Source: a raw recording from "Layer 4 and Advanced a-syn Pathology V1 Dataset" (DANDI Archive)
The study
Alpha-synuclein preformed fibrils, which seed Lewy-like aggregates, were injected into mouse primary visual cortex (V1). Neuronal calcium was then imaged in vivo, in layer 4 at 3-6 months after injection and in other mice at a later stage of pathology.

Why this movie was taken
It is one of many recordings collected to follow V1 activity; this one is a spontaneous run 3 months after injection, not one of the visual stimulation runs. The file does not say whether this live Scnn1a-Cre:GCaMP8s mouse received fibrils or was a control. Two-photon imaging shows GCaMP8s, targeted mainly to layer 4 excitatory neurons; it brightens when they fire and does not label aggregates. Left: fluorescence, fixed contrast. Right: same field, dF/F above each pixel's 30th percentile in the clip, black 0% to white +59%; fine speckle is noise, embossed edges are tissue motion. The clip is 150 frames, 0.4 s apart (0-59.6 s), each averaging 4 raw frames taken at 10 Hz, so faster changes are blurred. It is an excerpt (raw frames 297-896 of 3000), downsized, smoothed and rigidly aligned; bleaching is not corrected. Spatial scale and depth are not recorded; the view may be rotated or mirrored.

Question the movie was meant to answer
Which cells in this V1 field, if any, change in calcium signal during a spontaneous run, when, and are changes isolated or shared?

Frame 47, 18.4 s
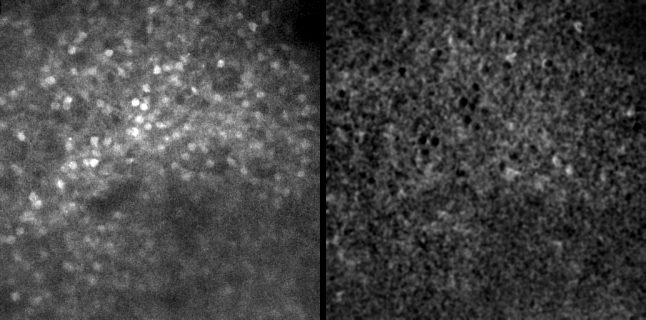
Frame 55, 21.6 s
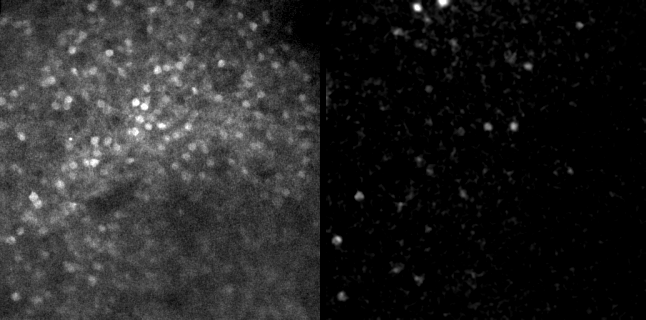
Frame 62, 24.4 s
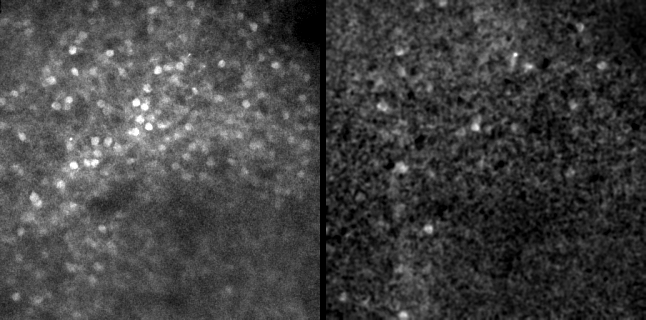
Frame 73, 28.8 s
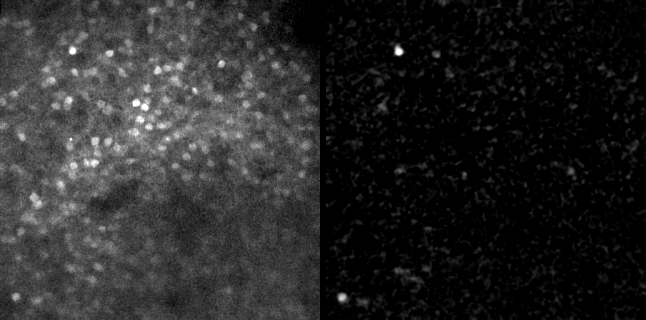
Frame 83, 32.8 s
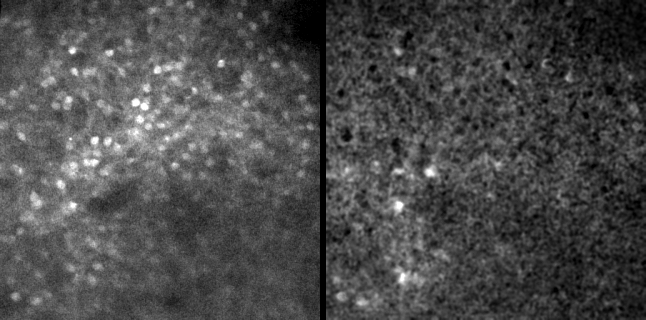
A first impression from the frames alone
One bright soma goes from a non-participant to a recurrent ring- or crescent-shaped signal. Frames: this cell appears to be one of the dark spots at 15.2, 16.0 and 18.4 s. A soma in the same place shows a weak ring or crescent at 40.8, 42.8, 43.6, 44.0, 51.2, 52.4, 57.6 and, faintly, 59.6 s. The notes describe only the crescent at 43.6 s. Known: GCaMP is mainly cytosolic, so a rim can be a real somatic response, while overexpressing cells can have filled nuclei and abnormal responses. Inference: the cell may have entered a weakly active state lasting many seconds, with signal restricted to its cytoplasm. A slow focus or lateral drift could also brighten one rim of a bright soma. The rim persists at 43.6-44.0 s with the tissue steady and no broad rise, which weakens motion but does not exclude drift.

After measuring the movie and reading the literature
Ring on a neuron is mostly tissue wobble
A bright brain cell that seemed to light up only at its rim in fact brightened across its whole body for about 14 seconds; sub-pixel tissue movement made the crescents, and whether the brightening was nerve activity or a small focus change cannot be settled from this clip.

What failed first: a sustained calcium state was not established. Separating calcium from focus needs a z-stack, a static second colour or the full unclipped recording, none available here. The substitute test went against calcium. The cell's excess at 40-54 s is 12.0% after allowing for field level and lateral shift (rank 1 of 222 somata), but 6.3% (rank 15) after allowing for changes in local texture and 3.8% (rank 48) when texture comes only from tissue without somata. That correction may also remove genuine slow activity, so it weakens calcium without excluding it. All four large jumps in that window coincide with field-wide rises. Over any window the cell ranks only 21 of 222, and long low plateaus occur in 30 of 222 somata here and in all four other movies counted.

What holds: the crescents follow movement. The brighter side of the rim tracks the local tissue shift, measured without the cell (r=-0.77 and +0.88), with a positive component along the shift in 99% of 97 frames. The same sign is found in 40 of 40 bright somata in this movie and the law in five of five others, weakly in the dim deep one. This meets the first reader's refutation criterion. Crescents also occur at 19.6 and 34.8 s, before the supposed state.

The brightening is not confined to the rim. The centre exceeds the rim in 33 of 36 frames and 11 of 12 steady ones; only 2 of 8 cited frames have a brighter rim. A moving, evenly brightening soma beats a moving annulus in 33 of 36 frames, though on rim pixels alone the two nearly tie (r 0.86 against 0.84). A dim nucleus filled by out-of-focus light is therefore not excluded.

Could processing have produced it? Partly. Rigid alignment left sub-pixel shifts, four-frame averaging blurs motion and onsets, and a ratio to the 30th percentile of this excerpt turns edge shifts into crescents. Left-panel clipping did not make the ring. The 14 s excess could also be a focus change revealed by the same ratio.

Dark spots at 15-18 s are shared with the other very bright cells; an additive background over a high baseline is my inference.

Nearest opened paper: PMC5559509, on soma displacement misread as activity. Nothing biological is left as new. No source paper was found, and fibril status is unknown, so no disease reading is justified.

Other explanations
(a) Signal restricted to cytoplasm around an unresponsive nucleus. For: rim above core at frames 103 and 145 (2 of 8 cited), rim-only fit nearly tied. Against: core above rim in 33 of 36 frames and 11 of 12 steady ones, 33 of 36 whole-cell fits. Out-of-focus light could fill a silent nucleus, so it is not excluded. About 5%.

(b) Focus change after the 34-38 s motion produced the brightening. For: local texture differs after 34 s from 20-34 s (r -0.42 to -0.50); correcting for soma-free texture cuts the excess from 12.0% to 3.8%, near the training sd of 3.5, and the rank from 1 to 48 of 222. Against: texture components are slow and may absorb any long change or neuropil activity; texture stays similar at 55-60 s (r 0.20, 0.44) while the cell falls back. About 35% as main cause.

(c) Additive or gain fluctuation of the field. For: all 4 jumps above 8% in the window coincide with field-wide rises, r=0.67 between the cell's jumps and the field's. Against: excess stays above zero in 36/36 frames after allowing for field level. Contributes; about 10% as main cause.

(d) Display clipping made the ring. Against: ratio core reaches 35.6% while the left core is saturated. Below 3%.

(e) Fibril- or overexpression-related abnormal cell. Untested: injection status and aggregates are unknown.

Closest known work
Nearest: PMC5559509 (opened in passages). It says cytoplasmic GCaMP forms a ring around the nucleus, so soma displacement perturbs inferred activity, and that motion events may be misread as activity. Same: motion mimicking signal. Differs: auditory cortex, whole-cell traces, static red control channel; no rim asymmetry in the passages read. What is left as new: only the measured rim-side law in this dataset, an expected consequence of that known artefact.

PMC7318612 (opened in passages): axial motion of a few microns brightens or dims structures. Same: the focus rival. Differs: synapses in V1.

PMC8643497 (opened in passages): layer 2/3 somatosensory neurons are hyperreactive 9 months after striatal fibrils, transient kinetics unaltered. Differs: area, layer, indicator.

PMC5904127 (opened in passages): nuclear-filled GCaMP accompanies distorted calcium dynamics. Differs: mainly cultured neurons.

PMC6971207 (not opened; abstract): layer 4 calcium imaging in mouse V1 during plasticity, not spontaneous plateaus.

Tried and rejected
Display clipping: rejected. Lateral motion as the whole explanation: rejected, simulated core at 40-54 s is 4.6% against 16.5% observed. State switch at frame 47: rejected, crescents at frames 50 and 88 and nothing sustained until about frame 101. Brightness ordering as the reason for dark spots across all cells: not supported (Spearman 0.02, 0.02, -0.13). Uniqueness of the plateau: rejected; its rank of 1 used a chosen window, and over any 36-frame window the cell ranks 21 of 222. Focus change: tested, not excluded. Not possible here: full 3000-frame traces, unclipped high-resolution nucleus, a static second colour or a z-stack.

